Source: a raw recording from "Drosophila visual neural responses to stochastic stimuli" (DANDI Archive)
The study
The authors change ion channel expression in single cell types of the fly motion-detection circuit and ask how the timing of excitatory and inhibitory inputs relates to the speed tuning of the direction-selective T4 (light edges) and T5 (dark edges) neurons. T4 receives excitation from Mi1 and Tm3 and inhibition from Mi4 and CT1.

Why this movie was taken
One of many recordings comparing manipulated flies with genetic controls; not chosen for what it shows. A living female Drosophila overexpresses the potassium channel slowpoke in Mi1; T4 and T5 in the optic lobe express GCaMP6f (brighter when calcium rises), imaged by two-photon at 930 nm. Left: fluorescence. Right: dF/F against each pixel's 25th percentile, -100% (black) to +790.9% (white). The session included sine-wave gratings; the stimulus and its timing in this clip are not stored. Clip: 0 to 59.69 s, raw frames 1-780 of 12762, 4 averaged per frame (about 0.31 s), assuming 13 Hz (a header says 3 Hz). No scale. Frames appear already motion-corrected; 661 raw frames were moved back, lost parts left black, so margins, jumps and straight-edged blocks may be processing artefacts. Stripes or uniform flicker are probably stray stimulus light.

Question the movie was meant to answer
Do T4/T5 calcium signals change during the visual session in this fly, and if so where and when?

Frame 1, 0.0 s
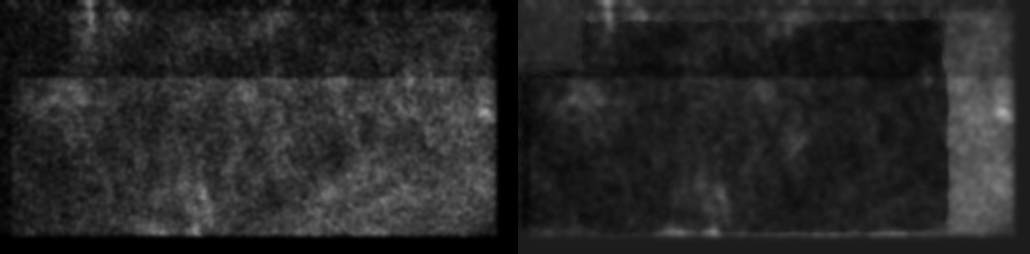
T4 and T5 are the fly's first direction-selective neurons. In other work, T4 dendrites in the medulla compare fast excitation from Mi1 and Tm3 with slower inhibition from Mi4 and CT1, offset in space, so that a light edge moving one way depolarizes the cell and opens calcium channels. T5 does the same for dark edges in the lobula, using different, Tm-type inputs, and both send axons to four direction-specific layers of the lobula plate. Here Mi1 carries extra slowpoke, a calcium-activated potassium channel that should repolarize it sooner. The experiment asks whether briefer or weaker Mi1 excitation shifts T4's speed tuning; T5, which lacks direct Mi1 input, should be less affected.

GCaMP6f reports calcium in T4 and T5 together, and at this moment most of their neurites are probably near resting calcium: fluorescence is dim and grainy across the neuropil, with only a few small brighter patches, including one at the far edge of the tissue in view. Those could be active terminals or simply denser labelled processes. No layers or single cells can be identified. The straight-edged step and the bright dF/F band follow motion-correction borders, where lost pixels distort the baseline, so neither indicates activity.

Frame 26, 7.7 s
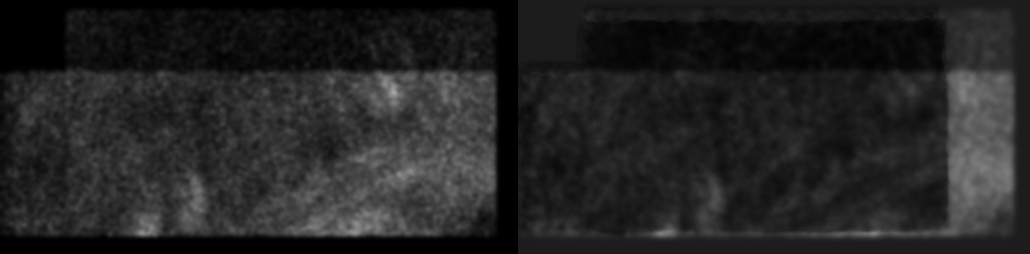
T4/T5 activity is low for most of this interval, and the most visible change, in one small cluster of neurites, looks at least partly like brain movement. The cluster, dim at the start, is bright by 0.3 s, stays bright with a changing outline until about 4 s, is nearly gone at 6.5 s and is returning at 7.7 s. It is strongest when the tissue has slipped a little within the imaged window, around 0.6 and again at 2 to 3.5 s, as expected if a labelled process passes through the focal plane. Some calcium change could be mixed in, because its signal clearly rises rather than only moving.

A weak brightening, about 20% above the quiet level, also covers much of the neuropil around 2 to 3.5 s, including the parallel neurites, which may be axon bundles. Part of it ends at a straight vertical border, so it may be stray light or an artefact rather than a shared calcium rise. From about 4.5 to 7.5 s the neuropil is at its dimmest. The small arched neurite at the lower edge persists, so it is probably stable anatomy. No clear response shared across T4/T5 is evident, and Mi1's extra slowpoke cannot be judged here.

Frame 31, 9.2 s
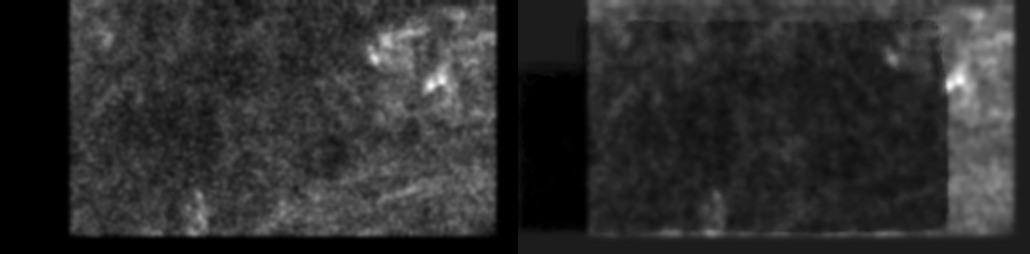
A group of T4/T5 neurites on the side of the earlier cluster becomes bright by 9.2 s, and a calcium rise is now the better explanation for part of it. A compact patch appears here between 8.9 and 9.2 s, nearly doubling its signal, while the tissue hardly moves within the imaged window. Its tissue was already sampled, and dim, over the preceding second. Other flies in this dataset, including controls, begin to brighten at about 8 to 10 s as well, which suggests that something visual starts near this time. The arched process beside it lies in tissue missing or only partly sampled just before, so its onset cannot be timed.

The earlier cluster is different. It brightens at 8.0 s, fades by 8.3 s and is an oblique streak at 8.6 to 8.9 s, and its peak coincides with a brief real slip of the tissue, so movement in depth explains it more simply. The small arched neurite at the lower edge stays nearly in place. The patch's high dF/F falls at the band where lost pixels lower the baseline, but its raw fluorescence also rises. The rest of the neuropil brightens only slightly, so no T4/T5-wide response is visible.

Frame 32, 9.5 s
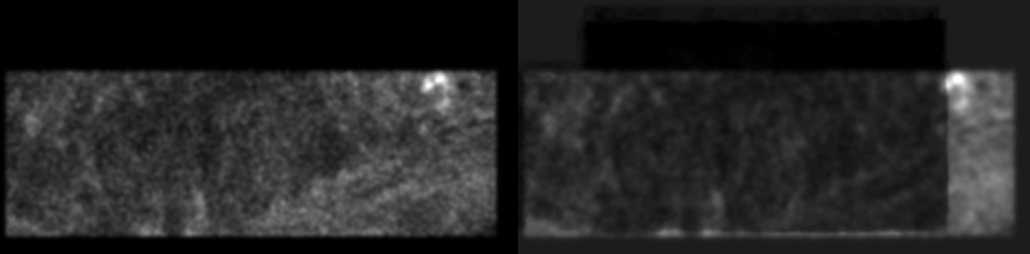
A small part of the T4/T5 arbor stays bright, and it now reads as one labelled neurite with raised calcium. The two lobes of the compact patch keep their spacing and nearly their position from 9.2 to 9.5 s, while a faint curved tail beside them becomes clearer, giving a hook. This could be a process with two swellings, possibly synaptic terminals, though its cell type and layer cannot be told.

The patch brightens slightly without changing its main outline, as calcium entering a fixed process would do. The frame borders shift between these frames, but the tissue keeps its place within the imaged window, so the shift comes from the motion correction rather than from the brain. A small change in depth could still help reveal the tail, and the patch's high dF/F is exaggerated by the distorted baseline.

The nearby parallel neurites hardly change in brightness, and the arched neurite at the lower edge persists, so nothing points to a shared T4/T5 response. The arched process seen at 9.2 s lies mostly in the lost region and cannot be followed.

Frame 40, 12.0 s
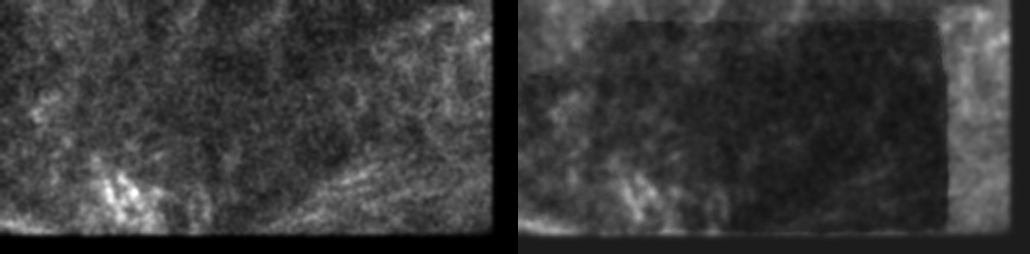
The T4/T5 neurites in the two-lobed patch dim gradually from 9.5 to 11.1 s, most simply because their calcium falls. The tissue keeps its place in the imaged window and the landmarks below it stay recognisable over this time, although the lobes blend together and the tail outlasts them as a spot, so a small depth drift may contribute. Elsewhere the neuropil is about 20% brighter than in the quiet seconds before, and the parallel neurites sharpen.

By 12.0 s a striped cluster of neurites lights up abruptly beside the small arched neurite at the lower edge. Its region was already rising at 11.7 s and is then about three times its resting level. GCaMP6f can rise this fast, and the arched neurite and parallel fibres stay in place, so this is a local calcium response rather than a refocused plane. Other flies in this dataset, controls included, also become active on this side of the neuropil at about 11.4 to 12 s. A visual stimulus reaching the part of the field that these T4/T5 neurons watch is therefore the likely cause. Most of the remaining neuropil is not yet strongly active.

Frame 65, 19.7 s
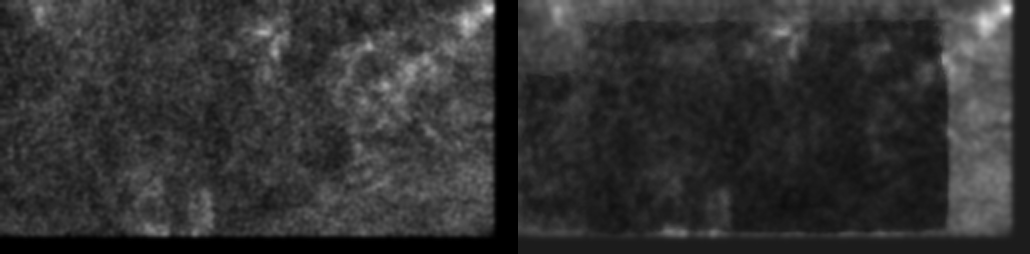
A wave of calcium sweeps through the T4/T5 neurites, the clearest visual-type response so far. The striped cluster of 12.0 s hands over to a ring of neurites beside the arched neurite at 12.3 s, then to groups in the middle of the neuropil at 12.6 and 12.9 s, above the parallel fibres at 13.2 s, and toward the far corner by 13.5 to 14.2 s. It crosses the neuropil in about 2 s, raising about half of it by 50% or more above rest at some moment.

Because neighbouring T4/T5 neurons watch neighbouring points in space, an edge, bar or similar pattern moving across the eye would light them in this order, and each new outline is a new set of cells. The parallel fibres and the arched neurite stay where they are, so a sliding or tilting brain does not explain it. Other flies in this dataset, controls included, show a sweep in the same direction at the same time, which points to a shared stimulus.

Afterwards the far-corner group stays active and fades slowly and unevenly to 19.7 s, with a compact spot in the far corner peaking near 18.5 s. Whether this tail is continued stimulation or weak responses of a few cells cannot be told.

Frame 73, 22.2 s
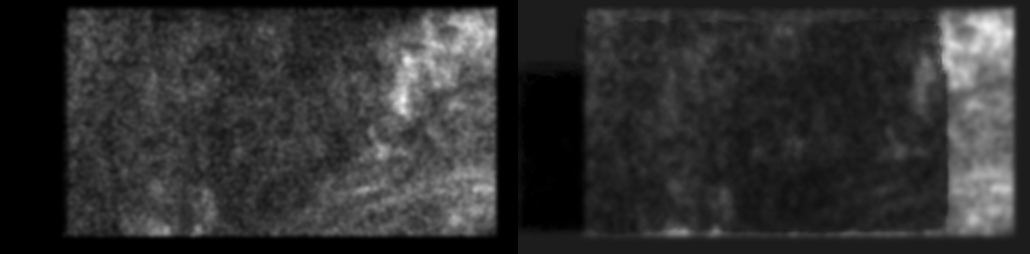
A group of T4/T5 neurites near the far corner becomes the brightest in view. A local calcium rise may contribute, but it comes with signs that the tissue plane changed. At 20.0 s the group is scattered puncta. By 20.6 s one edge has become an elongated streak, which is weaker at 21.2 s and strongest at 22.2 s, when a small patch also stands out beyond its end. The streak holds its outline and place from 20.9 to 22.2 s across a large correction shift, and its dF/F rises modestly just outside the distorted band, as expected if calcium enters a set of neighbouring processes.

However, the parallel neurites sharpen over the same interval, and the branched process near the top is gone at 22.2 s, although its region is sampled again. The small arched neurites at the lower edge change little, so tilt or uneven depth change fits better than a uniform shift. Most of the neuropil stays dim, which gives no sign of a T4/T5-wide response.

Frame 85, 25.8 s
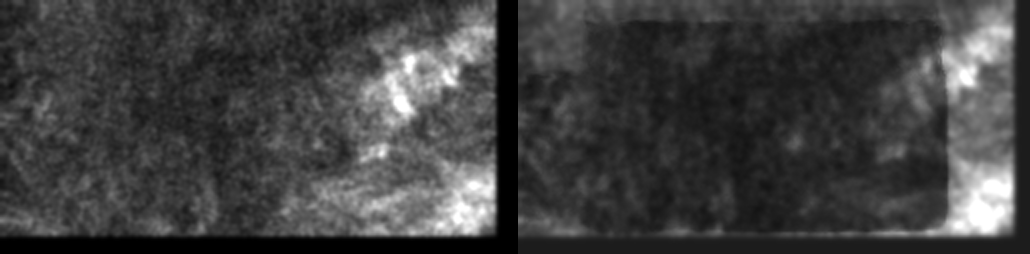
A second wave of calcium crosses the T4/T5 neurites, in the same direction as the one that began at 12 s. A group beside the arched neurite at the lower edge lights up at 24.3 s, a knot in the middle of the neuropil follows at 24.9 s, a diffuse oblique band at 25.2 s, and the neurites toward the far corner peak at 25.5 to 25.8 s. It takes about 1.5 s and again touches about half of the neuropil. The landmarks keep their places, and several other flies in this dataset show a sweep in this direction at about 24 to 26 s. A pattern moving across the eye a second time is the best explanation, with each retinotopic group of cells responding in turn.

The wave meets tissue that was already active. The far-corner group has been bright since about 22 s, and the small patch beyond its streak is a forked process by 23.4 s. A compact group below the outer end of the parallel bundle flickers from 22.5 s and then jumps to almost three times its resting level at 25.8 s, when the fibres brighten too. Neither responded much during the first sweep. These neurites may therefore prefer something that differs between the two passes, perhaps the contrast of the edge, since T4 follows light edges and T5 dark ones.

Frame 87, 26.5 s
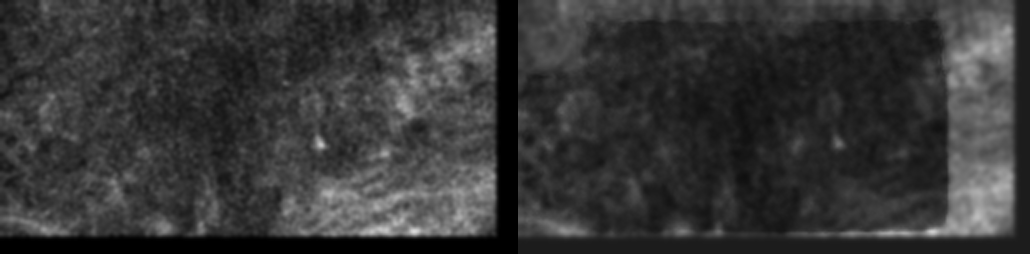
The two brightest groups of T4/T5 neurites fade together within about 0.6 s, as expected when the sweep of the previous second has left the neuropil and calcium entry stops. GCaMP6f signals can fall this fast. The group below the outer end of the bundle drops from almost three times rest to about 60% above it, and the brightness of the whole neuropil falls with it, while the arched neurite and the parallel fibres keep their places. Other flies in this dataset also dim after about 26 s.

The far-corner group becomes a granular streak at 26.2 s and a diffuse patch by 26.5 s, and a dark round profile, perhaps an unlabelled process or trachea, becomes clearer beside it. Fine, wavy fibres also emerge across the bundle. Structures like these can appear simply because bright neighbours stop masking them, although a small depth change cannot be excluded.

A compact spot above the bundle appears at 26.2 s and is sharper at 26.5 s in nearly the same place. It could be an active terminal or a labelled process newly in focus. The rest of the neuropil is dim.

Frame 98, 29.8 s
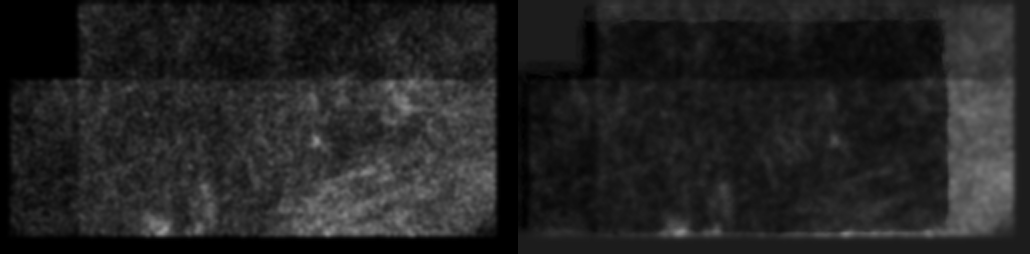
The T4/T5 neurites show no convincing new calcium rise over these 3 s, and the compact spot above the bundle now reads more as a stable labelled process than as a brief response. It stays in nearly the same place throughout, dims and blurs around 27.7 to 28.3 s, then is compact again at 28.6 and 29.8 s. A single GCaMP6f transient would probably have decayed by then, though sustained or repeated calcium entry is not excluded.

The parallel neurites are diffuse around 27.1 to 28.3 s and resolve into clear oblique fibres at 28.6 to 29.2 s, so changing depth or tilt could account for both. The far-corner group again switches outline, from a streak at 28.6 s to a lobed patch at 29.8 s, while the small arched neurites persist. The curved lower process, back at 26.5 s, fades by 27.7 s before its tissue is lost from the frame. The later darkening there comes from missing pixels, not falling calcium.

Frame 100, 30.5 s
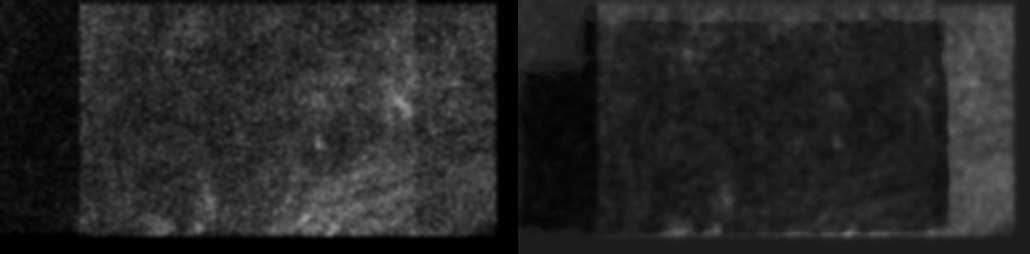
The T4/T5 neurites show no convincing calcium response here, and the far-corner group again changes shape rather than simply brightening. Its lobed patch at 29.8 s has a short side branch at 30.2 s and narrows to an oblique streak by 30.5 s, with little dF/F change. Calcium entering a fixed set of terminals should raise their signal within the same outline, so another small change in depth or tilt is more likely. The side branch may not really have gone, because part of its region is undersampled at 30.5 s.

The parallel fibres are sharpest at 30.2 s and more diffuse at 30.5 s, and the patch at the lower edge flattens and dims, which also fits uneven tissue movement. The compact spot dims only slightly and holds its place, supporting a stable labelled process. The upper neuropil's brightening follows the return of lost pixels, so it does not indicate a T4/T5-wide response.

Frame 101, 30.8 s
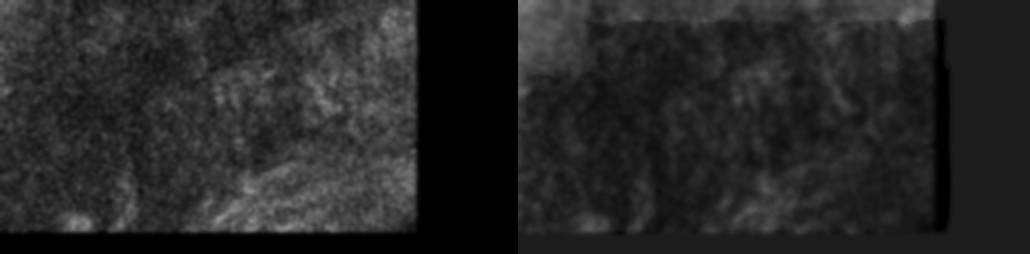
The T4/T5 neurites show no clear calcium response between 30.5 and 30.8 s. The labelled tissue is displaced as a unit: the parallel fibres, the lower-edge patch, the upright process beside it and probably the far-corner group all move the same way by a similar amount. The border of the imaged window moves by the same amount too, so the brain has not moved; the motion correction has placed the frame differently. Calcium spreading through the arbor would light up new neurites, not carry existing outlines along together.

Some outlines also change after allowing for this displacement. The far-corner streak becomes lobed, a faint group above the fibres resolves into short strands, and the compact spot has no clear counterpart, so depth or tilt may have changed slightly. Local calcium entry could still add to the short strands.

Because displaced neurites are compared with another structure's baseline, the fibres' modest dF/F rise is unreliable here, even away from the borders.

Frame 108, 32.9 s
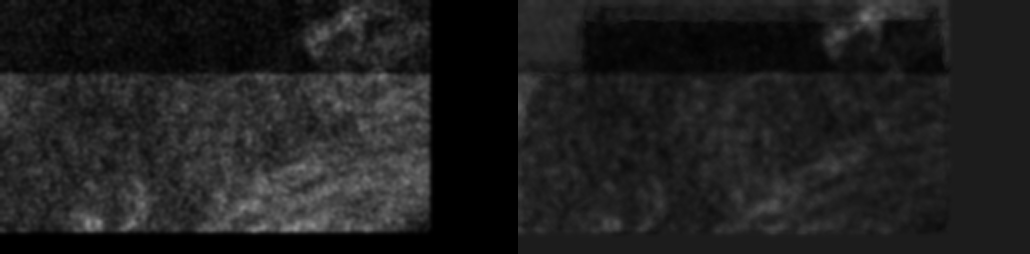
The T4/T5 neurites are mostly quiet, with small local changes and no convincing calcium response until the last moment. The strands above the parallel fibres become a fine network at 31.1 s and blur by 31.4 s, when a short upright process stands out at the fibres' inner end. By 32.0 s an oblique, rod-like neurite has appeared along the upper fibres, is sharpest at 32.3 s and merges into them by 32.9 s. Calcium entering one neurite could rise and decay this fast, but the fibres also blur and then resolve, so a small depth change may contribute. The small patch and arched neurite at the lower edge persist.

At 32.9 s a branched group, probably the far-corner neurites, stands out in tissue only partly sampled in the averaged frame. Missing pixels dilute its signal, so these neurites must be much brighter than their neighbours. The same tissue was sampled at 31.7 s and was dim, so it lit up within about 1.2 s, too fast for a change in labelling and well within reach of a calcium rise. Other flies in this dataset brighten at about 32.5 to 34.5 s, which suggests a visual stimulus has started.

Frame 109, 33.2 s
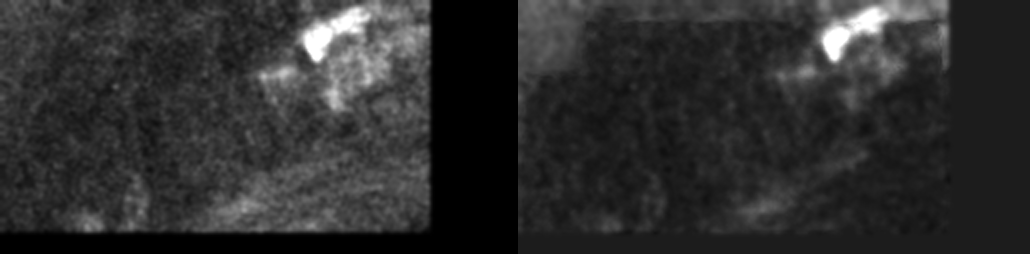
The far-corner T4/T5 neurites are now by far the brightest structures seen so far, and calcium is the best explanation. The bright group keeps the bent outline it had at 32.9 s, when its tissue was only partly sampled, so some of its apparent jump is missing pixels returning. Its extreme dF/F is exaggerated by the distorted baseline, but its raw fluorescence is exceptionally high, and this tissue was dim 1.5 s ago.

The lacy network beside it lights up as well. Its lower branch, in tissue sampled in both frames, goes from indistinct to clearly visible within 0.3 s, as expected if a stimulus is now driving neighbouring retinotopic cells. The lower-edge neurites hold their shape and position in the imaged window and the parallel fibres stay recognisable, so the focal plane is essentially unchanged. The response begins at the far corner, the side where the two earlier sweeps ended. The surrounding neuropil stays dim, so no T4/T5-wide response is evident at this moment.

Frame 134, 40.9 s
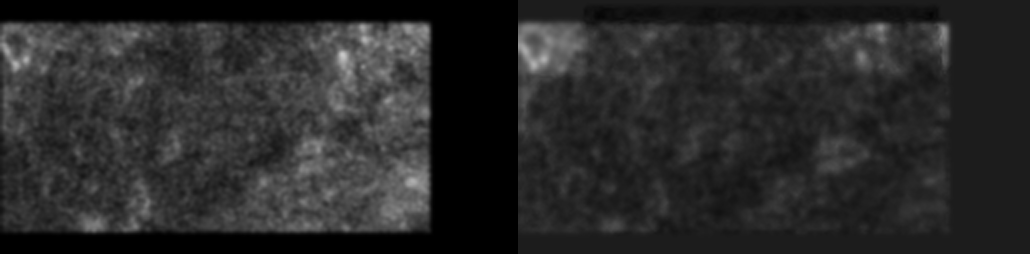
A wave of calcium crosses the T4/T5 neurites again, this time from the far corner toward the arched neurite and beyond, opposite to the two earlier sweeps. The front leaves the far corner at 33.2 s, passes above the parallel fibres at 33.8 s, lights the knotted group in the middle at 34.2 to 34.5 s, and reaches the side beyond the arched neurite by 35.1 to 35.4 s. The neurites it lights form a strip lying mostly beside, rather than on, those lit by the sweep at 12 s. Adjacent strips that prefer opposite directions are what neighbouring lobula plate layers should show, because T4 and T5 axons sort there by preferred direction [PMC5047565]. Other flies in this dataset show this reversed sweep at the same time, so a pattern moving the opposite way is the likely stimulus.

The parallel fibres and the compact group below them hardly respond, as in the first sweep. Far-corner neurites next to the starting point stay bright until about 36 s and then give way to an oblique chain at 36.9 s and a compact spot at 38.5 s. The loops at 39.7 s and the spot at 40.9 s are weaker and could be local calcium or small depth changes. The ring in the opposite corner, possibly neurites around an unlabelled profile, sits on a distorted baseline.

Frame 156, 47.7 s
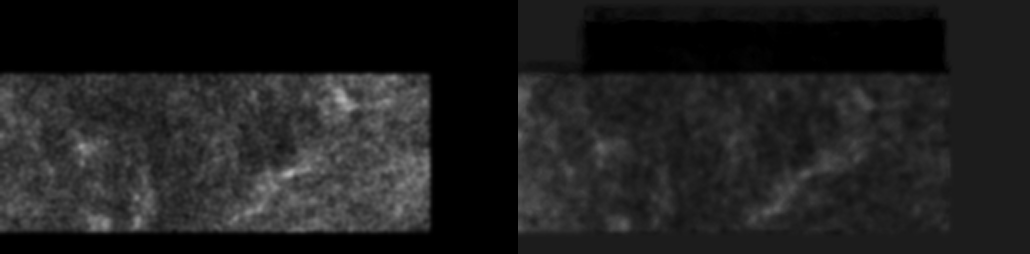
A fourth and stronger wave of calcium crosses the T4/T5 neurites, again from the far corner side toward the arched neurite. They are dim at 44.3 s. From 45.2 s the far-corner side lights up, and by 45.5 s it includes the parallel fibres and the compact group below them. The front moves to a line of puncta and a branched process at 45.8 s, to a knotted group with an arched branch in the middle at 46.2 to 46.5 s, and past the arched neurite at 47.1 to 47.4 s. It takes about 2 s and drives about two thirds of the neuropil at least 50% above rest. Correction shifts occur, but the lower-edge landmarks keep their places and shapes, and several other flies in this dataset show the same sweep at the same time.

The strip that preferred the sweep at 33 s leads again, while the strip beside it responds more to the opposite direction, at 12 and 24 s. This repeated preference is direction selectivity in T4/T5 terminals. The fibres and the group below them respond to this sweep and the one at 25.8 s, but hardly to those at 12 and 33 s, so they probably follow something other than direction, perhaps light versus dark edges. The oblique neurite along the fibres at 47.7 s is a remnant of this response.

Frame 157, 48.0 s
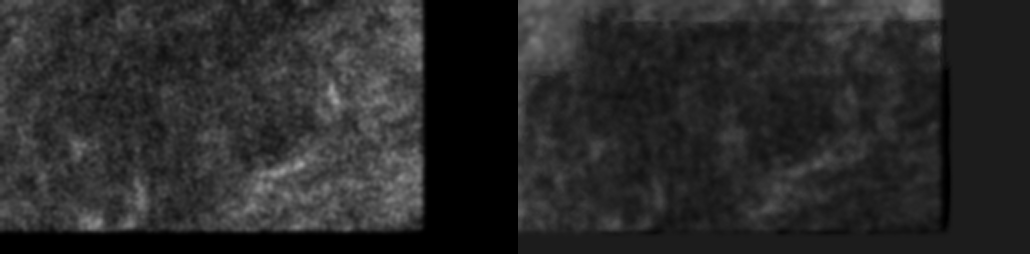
The T4/T5 neurites show no convincing new calcium response in this 0.3 s step. The far-corner group shrinks from a lobed patch to a thin upright process, losing its side lobe and some brightness. Ending calcium entry could dim it, but the oblique neurite along the fibres also keeps its outer segment while its inner part blurs into diffuse strands, so a small change in depth or tilt probably contributes.

The far-corner process, the lower-edge patch and a small patch above it all move sideways by about as much as the outer tissue border. This looks more like an error in the motion correction than neurites changing position. The upper neuropil returns with its restored pixels and is mostly dim in raw fluorescence. Its raised dF/F lies on the distorted baseline, so it gives no sign of a T4/T5-wide response, nor of the earlier far-corner-then-middle sequence starting again.

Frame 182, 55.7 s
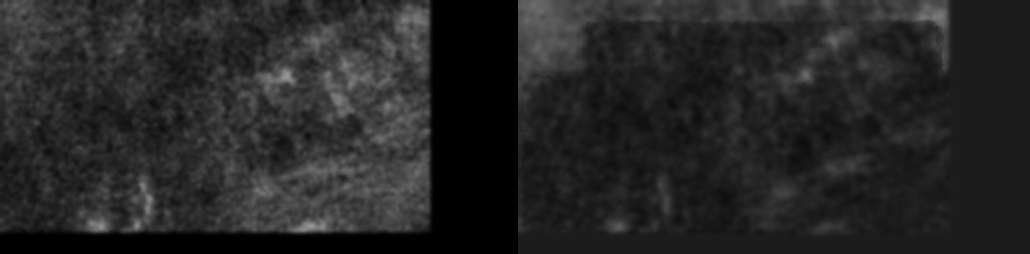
The T4/T5 neurites on the far-corner side brighten together from 48.9 to 49.5 s, a smaller episode than the sweep that ended before 48 s. The thin upright process becomes a bright core within a wedge of neurites, and puncta toward the middle, the parallel fibres and an outer patch below them brighten too. Most of this has faded by 50.5 s, a time course GCaMP6f can follow. The lower-edge neurites look fainter at 49.2 s but keep their shape and place, so local calcium entry is more likely than tilt. The activity covers less than a tenth of the neuropil and does not travel across it, so it differs from the sweeps; it could be a late response of cells facing one part of the stimulus, or spontaneous.

An outer streak, faint at 49.2 s, is brighter at 50.5 s and gone by 53.2 s. From about 51 s the neuropil is as dim as it has been, and the other flies in this dataset are also near their lowest level, which suggests a pause in the stimulus. A middle spot recurs near the earlier puncta and the far-corner patch returns weakly, probably labelled processes seen against a quiet background.

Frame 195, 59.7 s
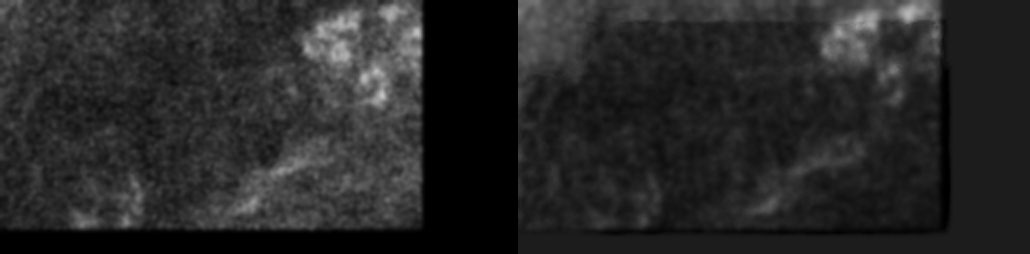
The T4/T5 neurites of the far-corner group brighten again, and a local calcium response is the best explanation. Their raw fluorescence begins to rise at 56.9 s, is about 75% above its level at 56.6 s by 58.2 s, dips at 59.1 to 59.4 s and partly recovers at 59.7 s, while the lobes largely keep their arrangement. Other flies in this dataset start to brighten at about 57 to 58.5 s, as a new stimulus would produce. The lower-edge neurites and fibres blur briefly at 56.9 s, then keep their shapes, so a short movement accompanies the onset but does not account for the sustained rise.

An oblique neurite along the fibres also brightens, is sharp by 58.5 s and is still present at 59.7 s. It is probably the one seen at 47.7 s, active again. The compact group beneath the lobes changes from a ring of puncta to a short streak and back, either because different terminals are active or because depth varies slightly.

The remaining neuropil stays dim, and no sweep has followed by the end of the clip. Without the stimulus record or a matched comparison, Mi1's influence cannot be judged.

